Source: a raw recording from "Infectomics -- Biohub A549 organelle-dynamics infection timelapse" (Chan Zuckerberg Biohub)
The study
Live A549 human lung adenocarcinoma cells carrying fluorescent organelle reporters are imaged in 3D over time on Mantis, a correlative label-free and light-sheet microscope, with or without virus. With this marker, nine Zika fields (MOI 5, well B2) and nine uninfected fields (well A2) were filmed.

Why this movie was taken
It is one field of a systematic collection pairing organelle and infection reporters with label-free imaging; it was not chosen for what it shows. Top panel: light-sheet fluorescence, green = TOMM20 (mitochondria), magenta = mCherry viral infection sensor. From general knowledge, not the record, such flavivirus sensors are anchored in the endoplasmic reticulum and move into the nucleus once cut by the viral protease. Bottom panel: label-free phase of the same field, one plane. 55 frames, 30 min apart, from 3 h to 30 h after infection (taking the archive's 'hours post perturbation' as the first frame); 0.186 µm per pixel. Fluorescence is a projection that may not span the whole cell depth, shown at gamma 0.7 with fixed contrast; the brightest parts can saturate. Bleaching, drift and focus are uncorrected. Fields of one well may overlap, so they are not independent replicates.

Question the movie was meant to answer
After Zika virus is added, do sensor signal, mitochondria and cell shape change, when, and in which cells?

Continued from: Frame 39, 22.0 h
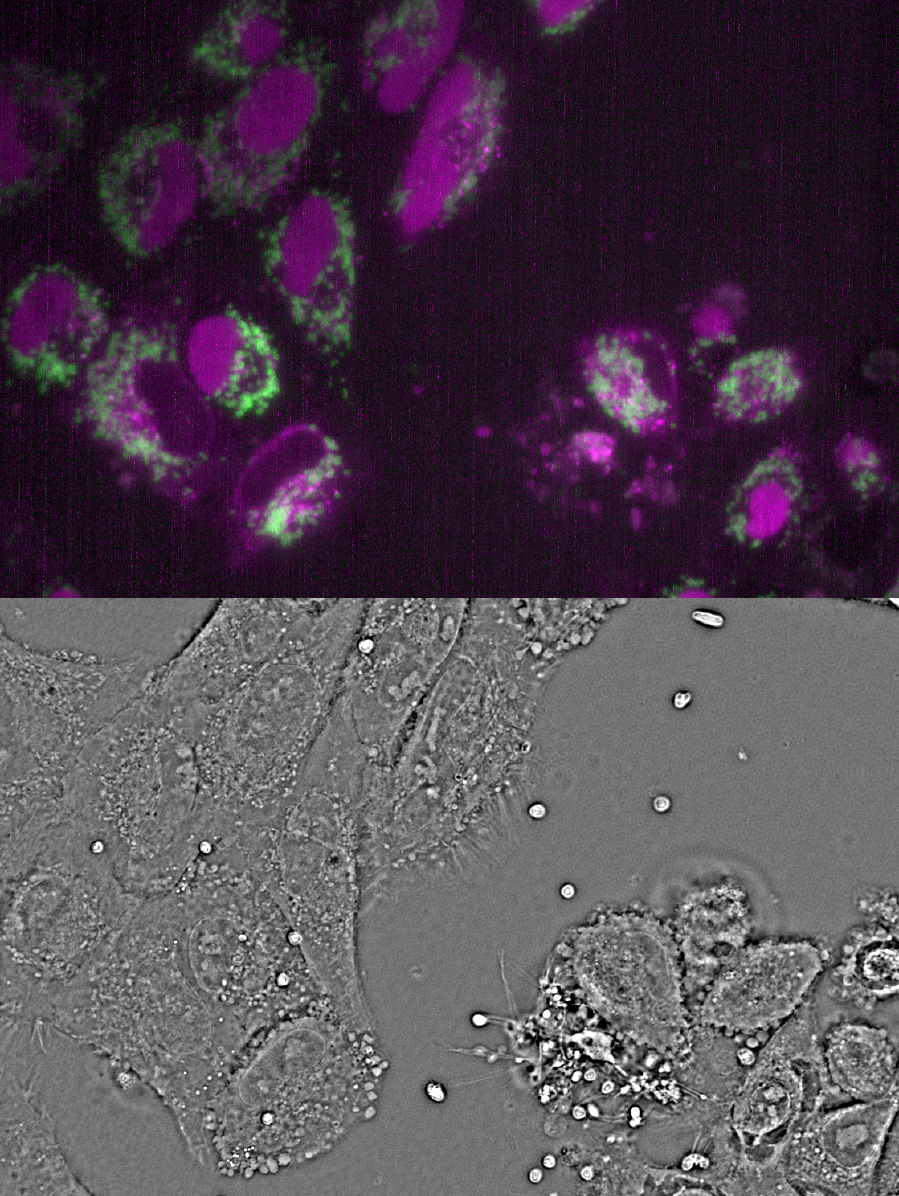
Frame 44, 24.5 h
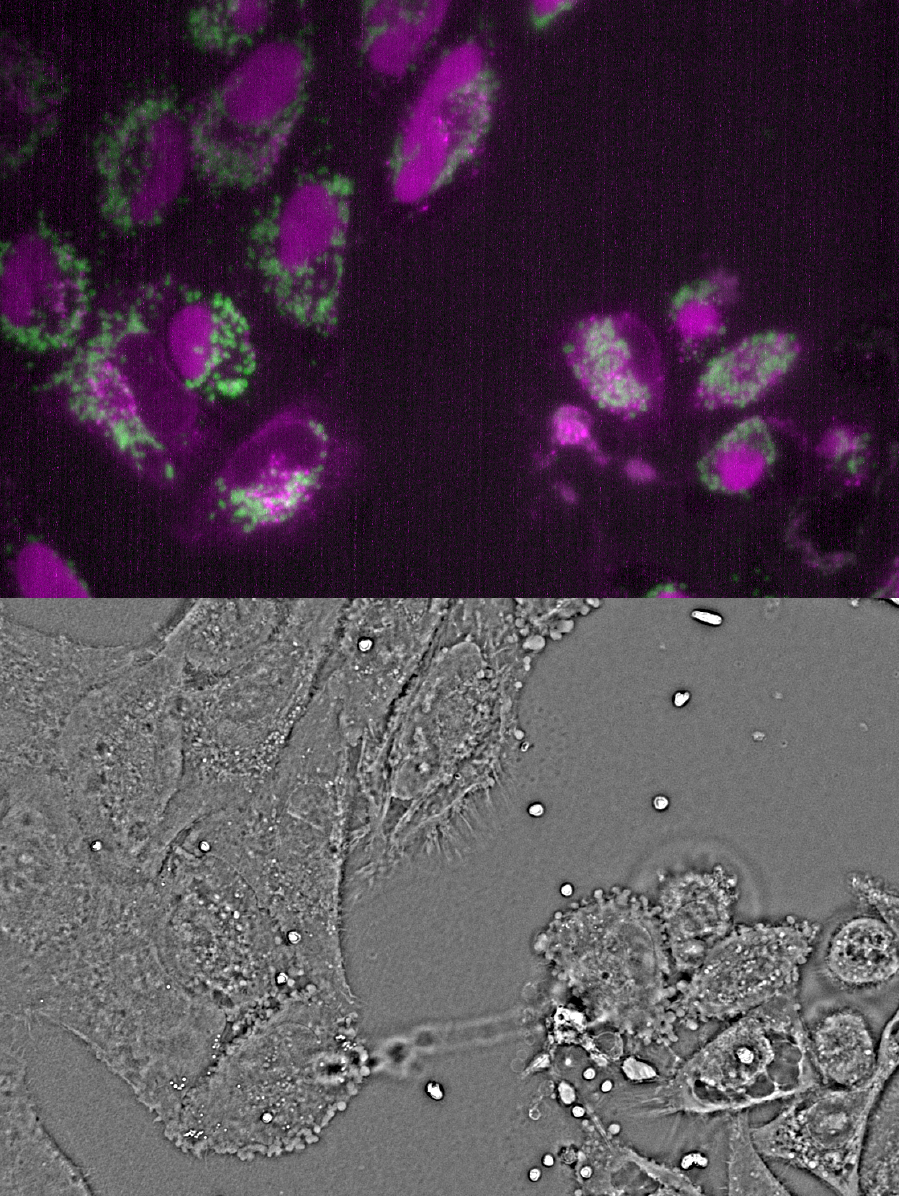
The large sensor-positive cell that died is being dismantled, and no second death is visible. Its retraction fibres and scattered fragments thin out from 22.5 h. By 23.0 h debris is strung across the gap, and by 24.0-24.5 h a thin, beaded strand joins the remnant to the larger island's blebbing cell. Stretched apoptotic membrane or a pulled-out retraction fibre is likely, and it need not connect the cytoplasm of the two cells. A compact mCherry mass stays behind as its TOMM20 weakens.

The smallest contracted cell shows itself to be alive and strongly sensor-positive: its mCherry mass becomes a larger, round, nucleus-like disc by 22.5-23.5 h, and TOMM20-marked mitochondria reappear around it. Since its nucleus was already filled at 14.5-16.5 h, this is mainly the cell settling back into the imaged depth, perhaps with further cleaved sensor added. The sensor-positive survivor keeps its filled nucleus and extends broadly into the vacated space, though large vacuole-like gaps surround its nucleus.

In the larger island, nuclei stay filled. Mitochondria beside one bright nucleus look more granular, fitting continued fragmentation, while the blebbing cell's nucleus remains dim.

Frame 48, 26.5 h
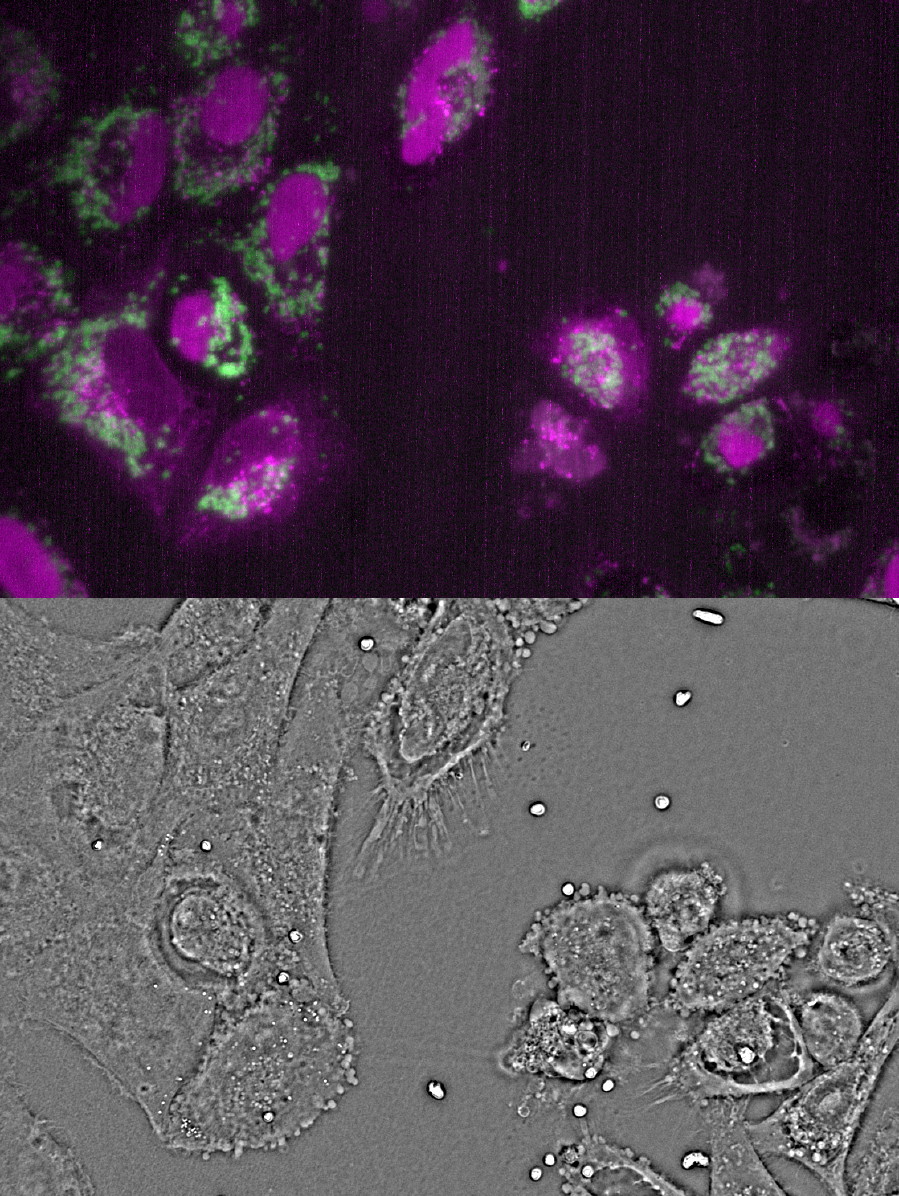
Contraction now reaches sensor-positive cells of the larger island. The cell with the bright nucleus and granular mitochondria draws in from 25.0 h, and by 26.5 h a clear gap surrounds it within the sheet. Its TOMM20-marked mitochondria cluster into a coarse crescent beside a still intact nucleus, so this is not mitosis; early death or enclosure by a neighbour remains possible. At the upper border, a sensor-positive cell withdraws from view between 25.5 and 26.0 h, leaving rounded blebs and a gap beside its spiky neighbour.

The larger island's blebbing cell loses its sharp mCherry rim around 25.5 h; puncta scatter and its nuclear interior becomes hazier, with only a broad, blurred rim left at 26.5 h. The nucleus does not become brighter than the cytoplasm, so a changed focal level or ER reorganisation explains this at least as well as late cleavage. The small island's rimmed cell blurs too, but a faint envelope remains.

The beaded strand releases from the blebbing cell by 25.5 h and recoils into the remnant, so it was a tether under tension. The remnant's compact mCherry mass becomes lobed and diffuse, probably from gathered fragments or further breakdown.

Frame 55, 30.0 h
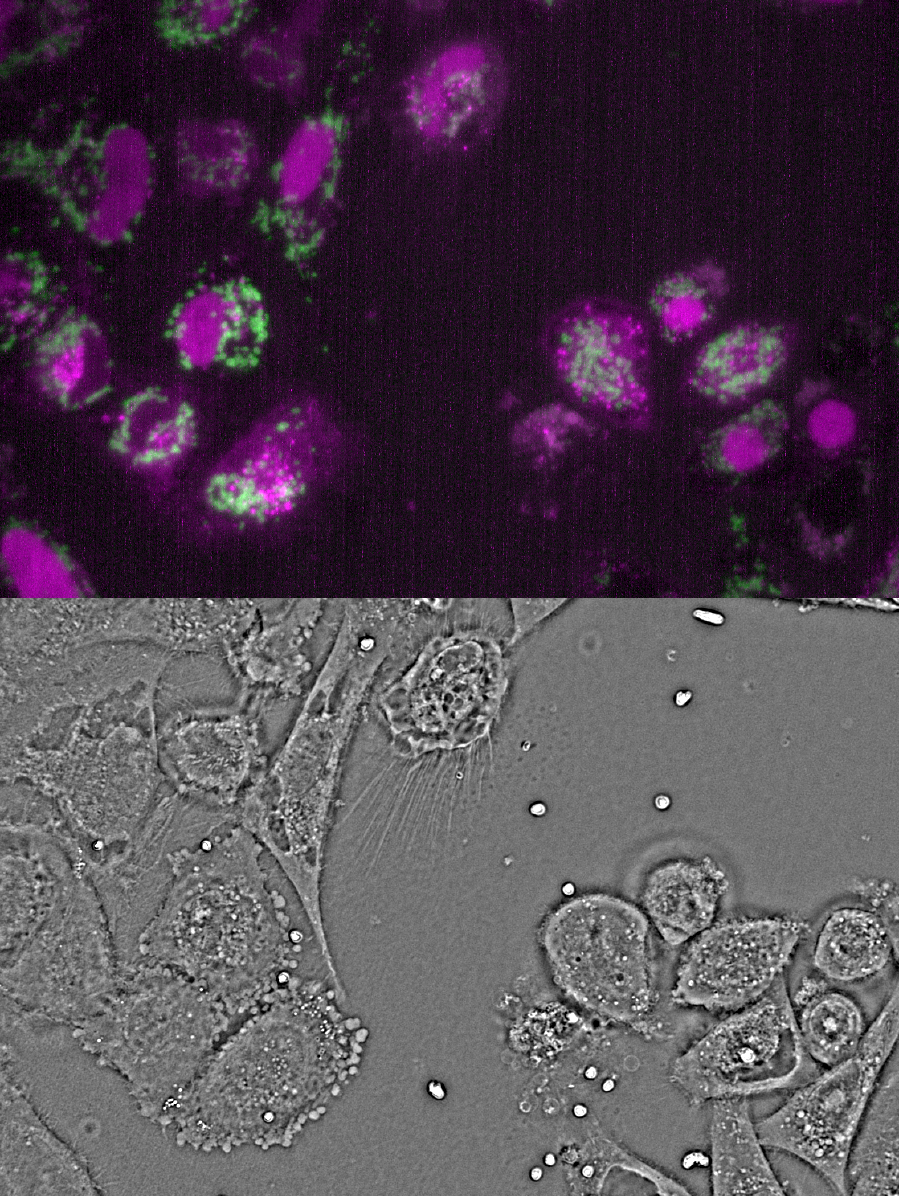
A549 cells are still dividing at 29-30 h, and a sensor-filled nucleus probably does not prevent it. In the larger island, the broad cell with a hazy nucleus rounds by 29.0 h, its mitochondria and mCherry mixing, and is two daughters by 29.5 h. It is the blebbing cell's sister, born at about 5.5 h, so it took roughly a day to divide, with nuclear mCherry never clearly above uninfected levels. Above it, a cell with a clearly filled nucleus draws in by 29.0 h as its mCherry disperses, consistent with soluble mCherry escaping when the envelope breaks down; it is round at 29.5 h, and by 30.0 h two small, rough cells suggest division.

The contracted cell with granular mitochondria spreads once its neighbour withdraws, so earlier enclosure now fits better than early death. TOMM20 still marks discrete, rounded granules there, supporting persistent fragmentation. At the upper border, a cell with a bright, lobed nucleus rounds on retraction fibres at 30.0 h as its nuclear mCherry becomes diffuse; mitosis or death remains open.

In the small island, the dead cell's mCherry fades, while one blebbing cell becomes smoother. The round lower daughter of the first division, which already carried an mCherry mass at 17-25 h, shows it as a full disc from 27.0 h, now without clear TOMM20. A nucleus brought into view is likely; mitochondrial loss or nuclear condensation remains possible.

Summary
These A549 cells pass from ordinary growth to viral protease activity, with different outcomes in neighbouring cells. From 3 to 9 h they kept dividing (pairs by 3.5, 5.5, 7.0, 7.5 and 9.0 h). TOMM20-marked mitochondria fragmented or clumped, then regathered beside new nuclei, and faint post-mitotic mCherry haze stayed within the range of uninfected nuclei. From 10.0 h several interphase cells contracted and blebbed, one of them in reversible pulses. From about 12 h mCherry rose gradually in several nuclei at once, as expected if NS2B-NS3 frees the sensor from the ER and mCherry enters the nucleus; in some cells it rose for many hours. One large sensor-positive cell collapsed at 20.0-20.5 h, apparently by apoptosis, about 8 h after its rise began, while others survived. Contracted cells split: the two daughters of the first division became sensor-positive, while others kept dim, mCherry-rimmed nuclei for hours. Cells still divided by 16 h and again at 29-30 h, probably including one with a filled nucleus.

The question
Partly. Sensor signal changes clearly: nuclei are dim to about 10.5 h, climb from 11.5-12.5 h, and many are filled by 19.0 h, though a few stay near uninfected levels to the end. Sampled uninfected fields showed no comparable filling to 30 h, so simple leak or light exposure does not explain it. The timing is close to a similar reporter in A549 cells, where nuclear entry was first seen at 8-9.5 h and nearly complete in single cells by 10-12.5 h (PMC5850402). Mitochondria shift from tubules to granules beside some filled nuclei by 19.0 h. Zika fragments mitochondria in neural cells (PMC7785723), but networks also shorten in uninfected fields over these hours, so little of this can be assigned to virus. Shape changes do not follow the sensor: blebbing begins in cells with dim nuclei and is common in uninfected fields, many filled cells stay flat, and one dies. Lasting collapse into blebs and debris appeared in both Zika fields examined, from about 20-21 h, and not in three uninfected ones. One field cannot give infection rates.

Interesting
1. Contraction and sensor readout are poorly coupled. Some blebbing cells kept dim nuclei to 24 h or later, while two others, probably sisters from the 3.5 h division, filled. Contraction could be stress common to this culture, with dim cells uninfected or cleaving poorly. The mismatch is fairly certain, its cause is not. Test: stain NS3 and double-stranded RNA after filming, count blebbing in all uninfected fields, and inhibit ROCK.

2. Sensor-positive cells may still divide. At 29.0-30.0 h a filled nucleus lost its mCherry as its cell drew in, and two small cells followed. Earlier, the daughters born by 16.0 h shared a modest signal, then one rose about threefold by 26.5 h while its sister lagged, so replication may be shared unequally. Confidence is moderate, because the late division is not fully resolved. Test: add a histone reporter, follow daughters, and stain viral RNA.

3. One blebbing cell kept an mCherry rim around a dim nucleus from 12.5 h to about 25 h, then blurred. Uninfected cells also show such rims, so it probably marks uncleaved sensor in the nuclear envelope. Whether cleavage followed is unclear, since the nucleus never outshone the cytoplasm and focus could explain the change. Test: full-depth imaging with an envelope marker, a protease inhibitor and an uncleavable sensor.

